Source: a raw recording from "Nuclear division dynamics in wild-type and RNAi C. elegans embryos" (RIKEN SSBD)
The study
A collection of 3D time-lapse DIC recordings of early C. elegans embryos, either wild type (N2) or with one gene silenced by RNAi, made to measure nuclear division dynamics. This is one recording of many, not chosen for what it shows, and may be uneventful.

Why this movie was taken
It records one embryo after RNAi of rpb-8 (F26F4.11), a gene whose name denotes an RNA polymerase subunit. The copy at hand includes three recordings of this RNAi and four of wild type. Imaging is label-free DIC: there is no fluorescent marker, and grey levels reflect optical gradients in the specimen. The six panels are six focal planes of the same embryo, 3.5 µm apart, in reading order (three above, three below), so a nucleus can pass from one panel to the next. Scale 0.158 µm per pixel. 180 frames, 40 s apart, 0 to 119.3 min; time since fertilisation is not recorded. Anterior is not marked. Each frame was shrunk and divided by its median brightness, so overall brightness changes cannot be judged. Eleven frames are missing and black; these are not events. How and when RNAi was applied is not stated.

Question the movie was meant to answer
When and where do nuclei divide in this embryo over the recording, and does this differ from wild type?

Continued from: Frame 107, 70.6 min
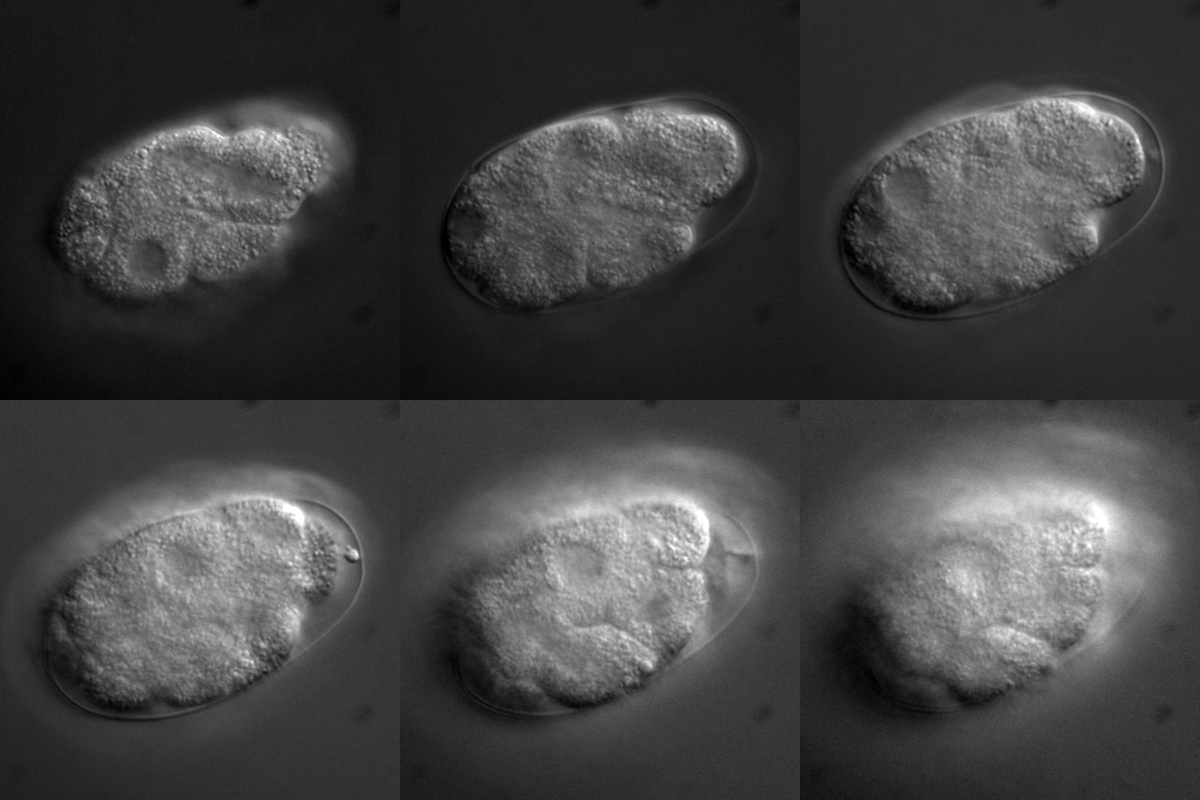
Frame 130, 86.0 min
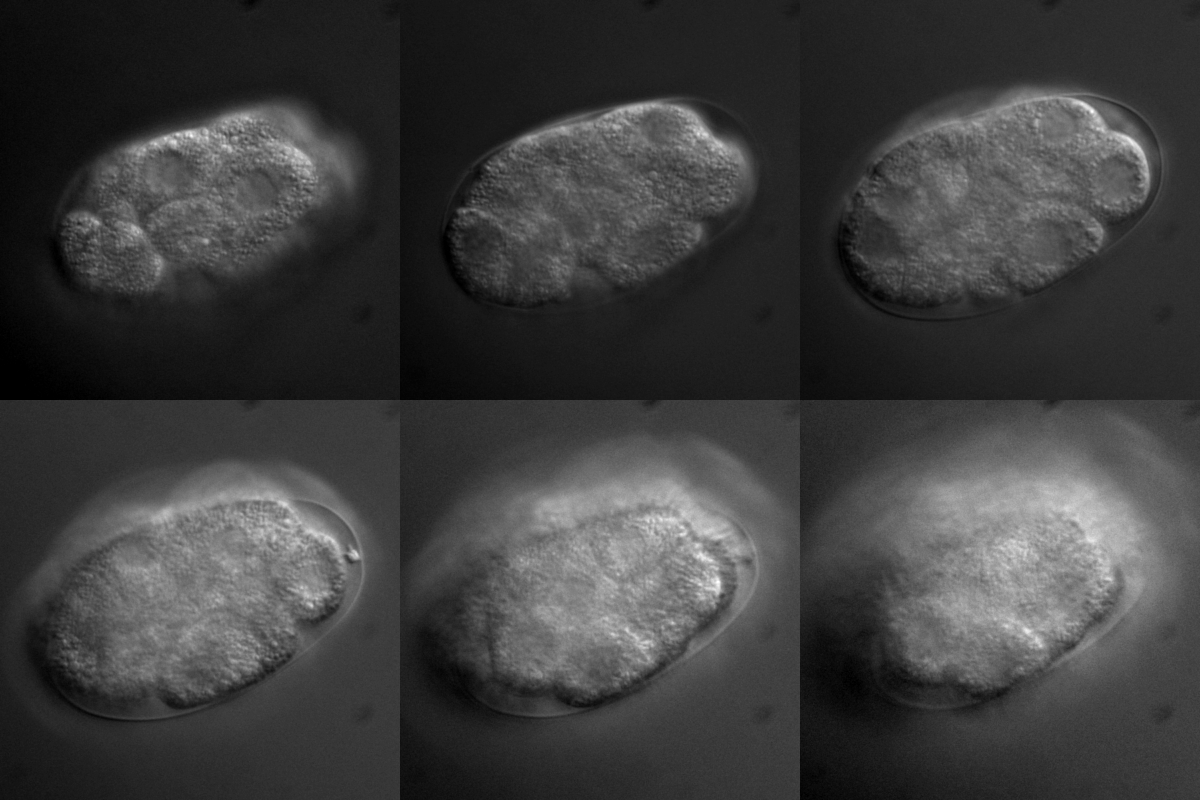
The embryo finishes the fourth AB division round, and its slower posterior lineages then divide while the AB cells rest in interphase. The clefts from 70.6 min resolve into separate cells by about 73–76 min, and their nuclei re-form as granule-free discs, still clear in several AB cells at 86.0 min.

The discs in presumed MS and E soften between about 77 and 79.3 min, probably as their envelopes break down, and the cells round up, opening a ventral notch between them. At 80.7 min a second ventral notch appears further posterior and cuts presumed E into an anterior and a posterior daughter, 22–23 min after the EMS furrow. Both notches then shallow as the cells flatten together. MS probably divides at much the same time, but its furrow is not resolved, so the order of the two is uncertain. By 85–86 min the anterior E daughter shows a new disc just under the ventral surface.

C rounds up, loses its disc by 83.3 min, and shows two lobes separated by a cleft at 86.0 min, indicating probable cytokinesis. P3 has not visibly divided.

The order AB, MS/E, then C remains broadly wild-type after rpb-8 RNAi. How long E's two daughters now wait before dividing will test zygotic transcription.

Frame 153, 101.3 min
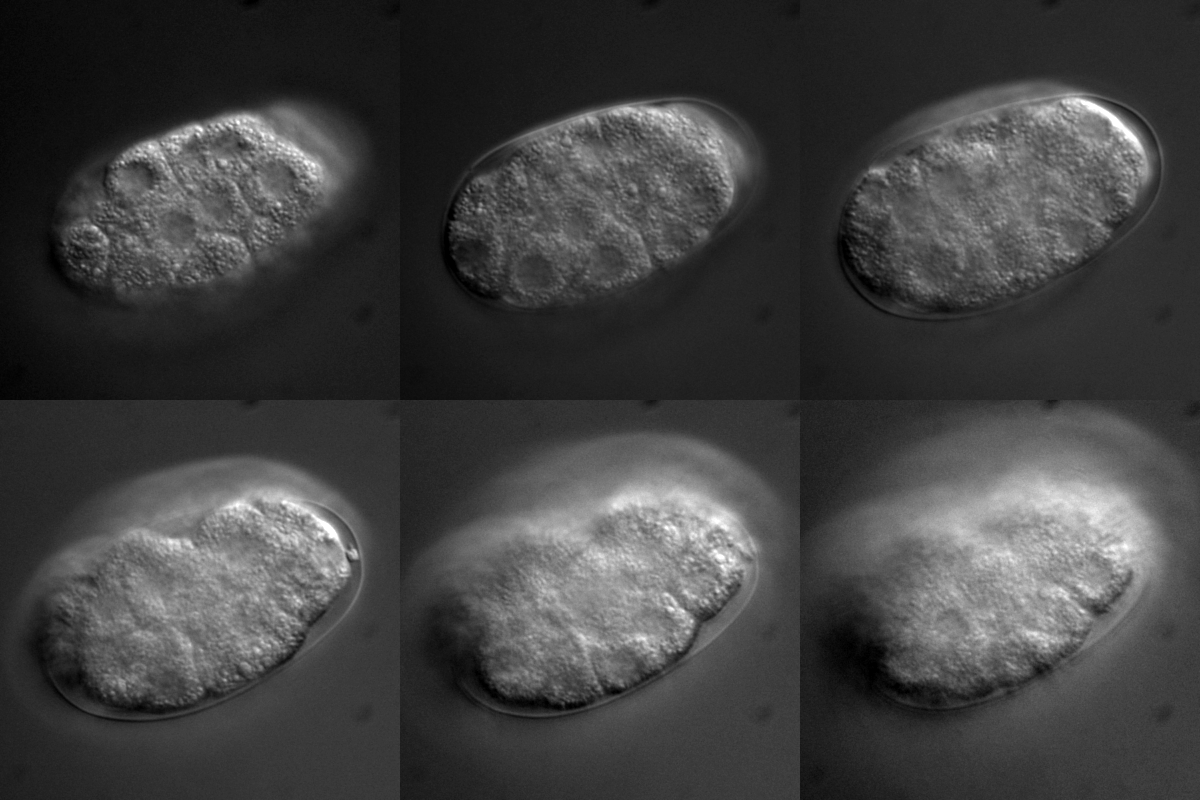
The AB lineage completes its next, fifth division round, then returns to interphase with smaller, more tightly packed cells. Several AB nuclei are still discs at 86–88.6 min. New clefts cut across the upper surface and anterior cap by 91.3 min, and nuclei re-form from about 93–96 min, becoming sharp by 101.3 min. This round comes roughly 20 min after the last, against 17–18 min before; wild-type AB cycles lengthen in the same proportion, so this is no specific rpb-8 effect.

A ventral cleft opens from about 95 min between presumed E's anterior daughter and the cell in front of it, probably an MS daughter. That cell has a clear disc at 98.6 min and loses it by about 101.3 min, probably through envelope breakdown, roughly 22 min after MS's own mitosis. The E daughter beside it behaves differently: its disc persists from 86 to 101.3 min, and a second persistent disc further posterior is probably its sister. Normally the E daughters' cycle lasts about 40–42 min against 22–24 min in the MS daughters (PMC4152275), so this divergence fits normal endoderm behaviour.

The E daughter's nucleus lies only about 6–9 µm beneath the ventral surface, and clear ingression is not seen. P3's division remains unresolved.

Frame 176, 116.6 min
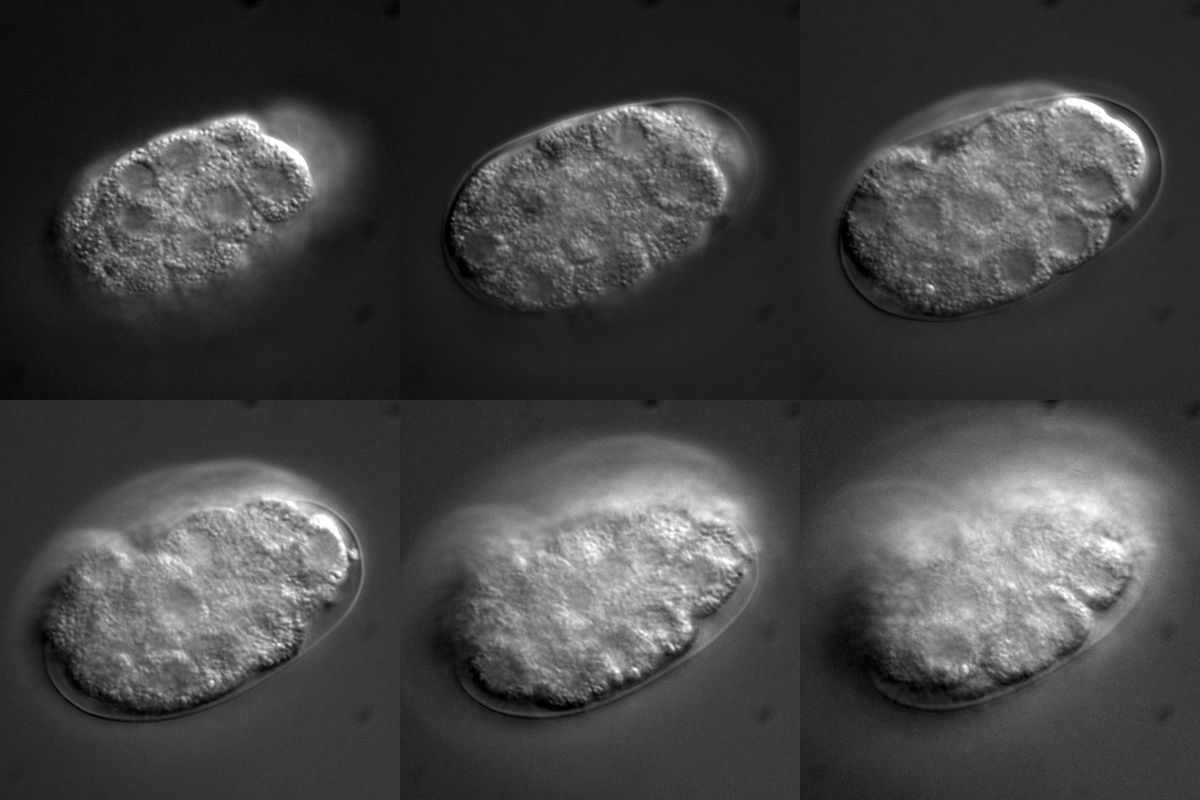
The posterior lineages take another turn at dividing while the presumed E daughters stay in interphase and begin to shift inward. The ventral cleft seen at 101.3 min shallows by about 106.6 min as the MS-side cells flatten. The anterior E daughter keeps its disc throughout, now about 36 min after E divided, while the neighbouring MS daughter lost its nucleus near 101 min. Its nucleus moves some 8–9 µm inward relative to the eggshell between about 87 and 116.6 min. The more posterior persistent nucleus also moves inward, by less. Undivided E daughters going deeper fit early endoderm ingression, although the cell outlines are too faint to show neighbours closing over them.

Two dorsal-posterior cells, probably C's daughters, keep clear nuclear discs until about 109–110 min and lose them by about 112.7 min. By 114–116.6 min smaller cells and new clearings occupy that region, so they have probably divided, roughly 26 min after C, though neither furrow is fully followed.

By 114–116.6 min, granule-free nuclei are clear in several anterior and central cells. Anterior and deeper dorsal cells then bulge and their clefts deepen, perhaps rounding before the next AB division. Lineage-specific timing therefore persists after rpb-8 RNAi, and E's long cycle argues against a severe loss of early zygotic transcription.

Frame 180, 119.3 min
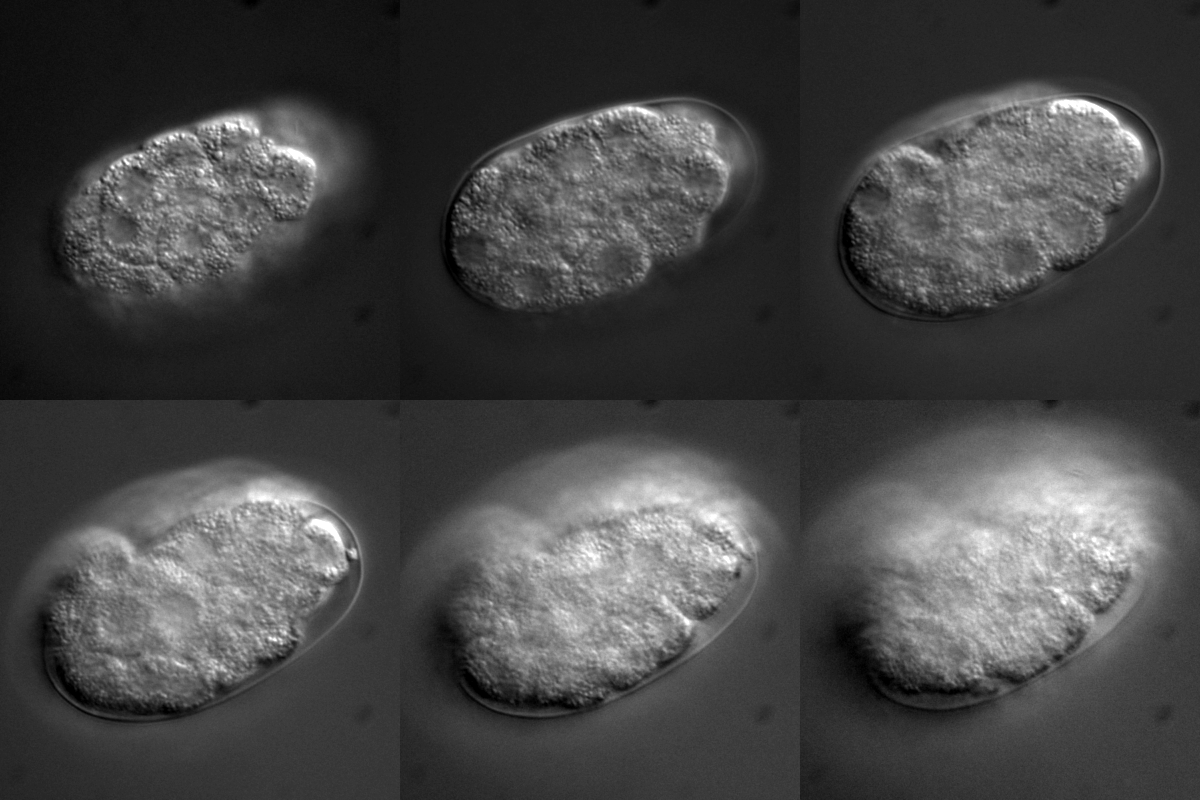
The AB lineage appears to be starting its next division round as the recording ends. The anterior cell beside the polar body keeps a granule-free disc until about 117–118 min, then rounds up, stands out from its neighbours and loses the nuclear outline by 119.3 min, probably through envelope breakdown. Discs in other upper anterior cells also fade, while several dorsal and posterior nuclei stay sharp. No new furrow is certain. This comes more than 28 min after the last AB round, continuing the normal lengthening without evident arrest.

The central nucleus, which belongs to the presumed anterior E daughter, is still a disc at 119.3 min, although softer, so this cell has not divided for at least 38 min. It now lies about 14 µm beneath the ventral surface, roughly 10 µm further in than at 87 min, and other cells probably lie over it. Its sister's nucleus also persists. Early ingression is therefore likely, though membranes closing over the pair are not resolved. At the posterior ventral cleft a neighbouring lobe bulges outward, which could be rounding or movement over the gap.

rpb-8 RNAi thus leaves division order, and probably the E lineage's pause and inward movement, broadly wild-type for two hours. Strong maternal supply or incomplete knockdown could explain this; transcription itself was not measured.

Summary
This zygote uses maternal stores to polarise, position spindles and run lineage-specific cell-cycle clocks. Cortical contraction formed a deep pseudocleavage furrow (4–10.7 min), which relaxed as the pronuclei met posteriorly at 11.3 min. They centred, probably by dynein pulling on microtubules, and their rims softened by 16 min while the membrane between them lasted past 16.7 min. The spindle formed obliquely at 18 min, aligned by 19.3 min, and furrowing from 20 min gave larger AB and smaller P1. AB furrowed at about 37 min and P1 at 40 min, producing a four-cell diamond.

The embryo then rolled in its shell (about 50–53 min). AB daughters divided at 53–55 min, EMS at 58 min and P2 at 61–63 min, giving eight cells. Later AB rounds followed at about 70 and 90 min, and AB nuclei were fading again at 118–119 min. E divided at about 80.7 min and MS probably near then, C by 86 min, an MS daughter entered mitosis near 101 min, and C's daughters at about 110–113 min. The presumed E daughters did not divide again before the end and moved inward. Between divisions, cells rebuilt nuclei and flattened together, probably through cadherin adhesion and falling cortical tension.

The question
The movie answers it largely. When and where nuclei divide is clear to eight cells: the first spindle (oblique at 18.0, long-axis by 19.3, furrow from 20.0), transverse AB division (36–37.3), P1 (40–40.7), AB daughters along the viewing axis (52.7–54.7), EMS (57.3–58.7) and P2 (61.3–64). Later rounds are approximate because small, stacked cells hide furrows; MS's furrow and P3's division are not resolved.

Order matches wild type, but the pace is slower. From the surges of movement at each division, successive AB rounds are about 16, 18 and 20 min apart, then more than 28. In three wild-type embryos they are about 13–14, 15, 17 and 23–25 min. The slowing, some 17–20%, is much the same in every round, including before transcription should matter. Two other rpb-8 RNAi embryos appear to fall in between. A uniform slowing of this kind points to temperature or general pace rather than to a late transcription failure; temperature and knockdown level are unknown, so it cannot be assigned to rpb-8, and near-normal order does not show that RPB-8 is dispensable.

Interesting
1. Pseudocleavage nearly divided the zygote (8.7 min), yet the oocyte pronucleus passed through its waist at 10.7 min. This could mean excess cortical contractility, shell compression or normal variation. The event is certain, but a link to rpb-8 is weak, and the three wild-type recordings examined begin too late to show pseudocleavage. Record wild-type zygotes from before pronuclear migration, then image myosin after RNAi.

2. The first spindle formed roughly 35–40° off the long axis at 18.0 min and swung into line by 19.3 min; in three wild-type embryos it was within about 12° as it elongated. Late rotation could mean weak or delayed dynein pulling, rescued by the elongated shell. I am moderately sure, as this is one embryo and a tilted axis could mislead. Track centrosomes with labelled tubulin in RNAi and wild-type embryos.

3. The nucleus of a presumed E daughter stayed intact from 86 to 119.3 min and moved about 10 µm inward, while the neighbouring MS daughter lost its nucleus at about 101 min. E daughters normally take about 40–42 min against 22–24 min for MS daughters, through a zygotic E programme, and divide early if gut is not specified (PMC4152275). This argues that enough early transcription survived in this embryo. I am fairly confident of the delay but less so of ingression, because membranes closing over the cells are unresolved. Follow labelled E nuclei and membranes for longer, and measure early zygotic transcripts and remaining rpb-8 RNA.

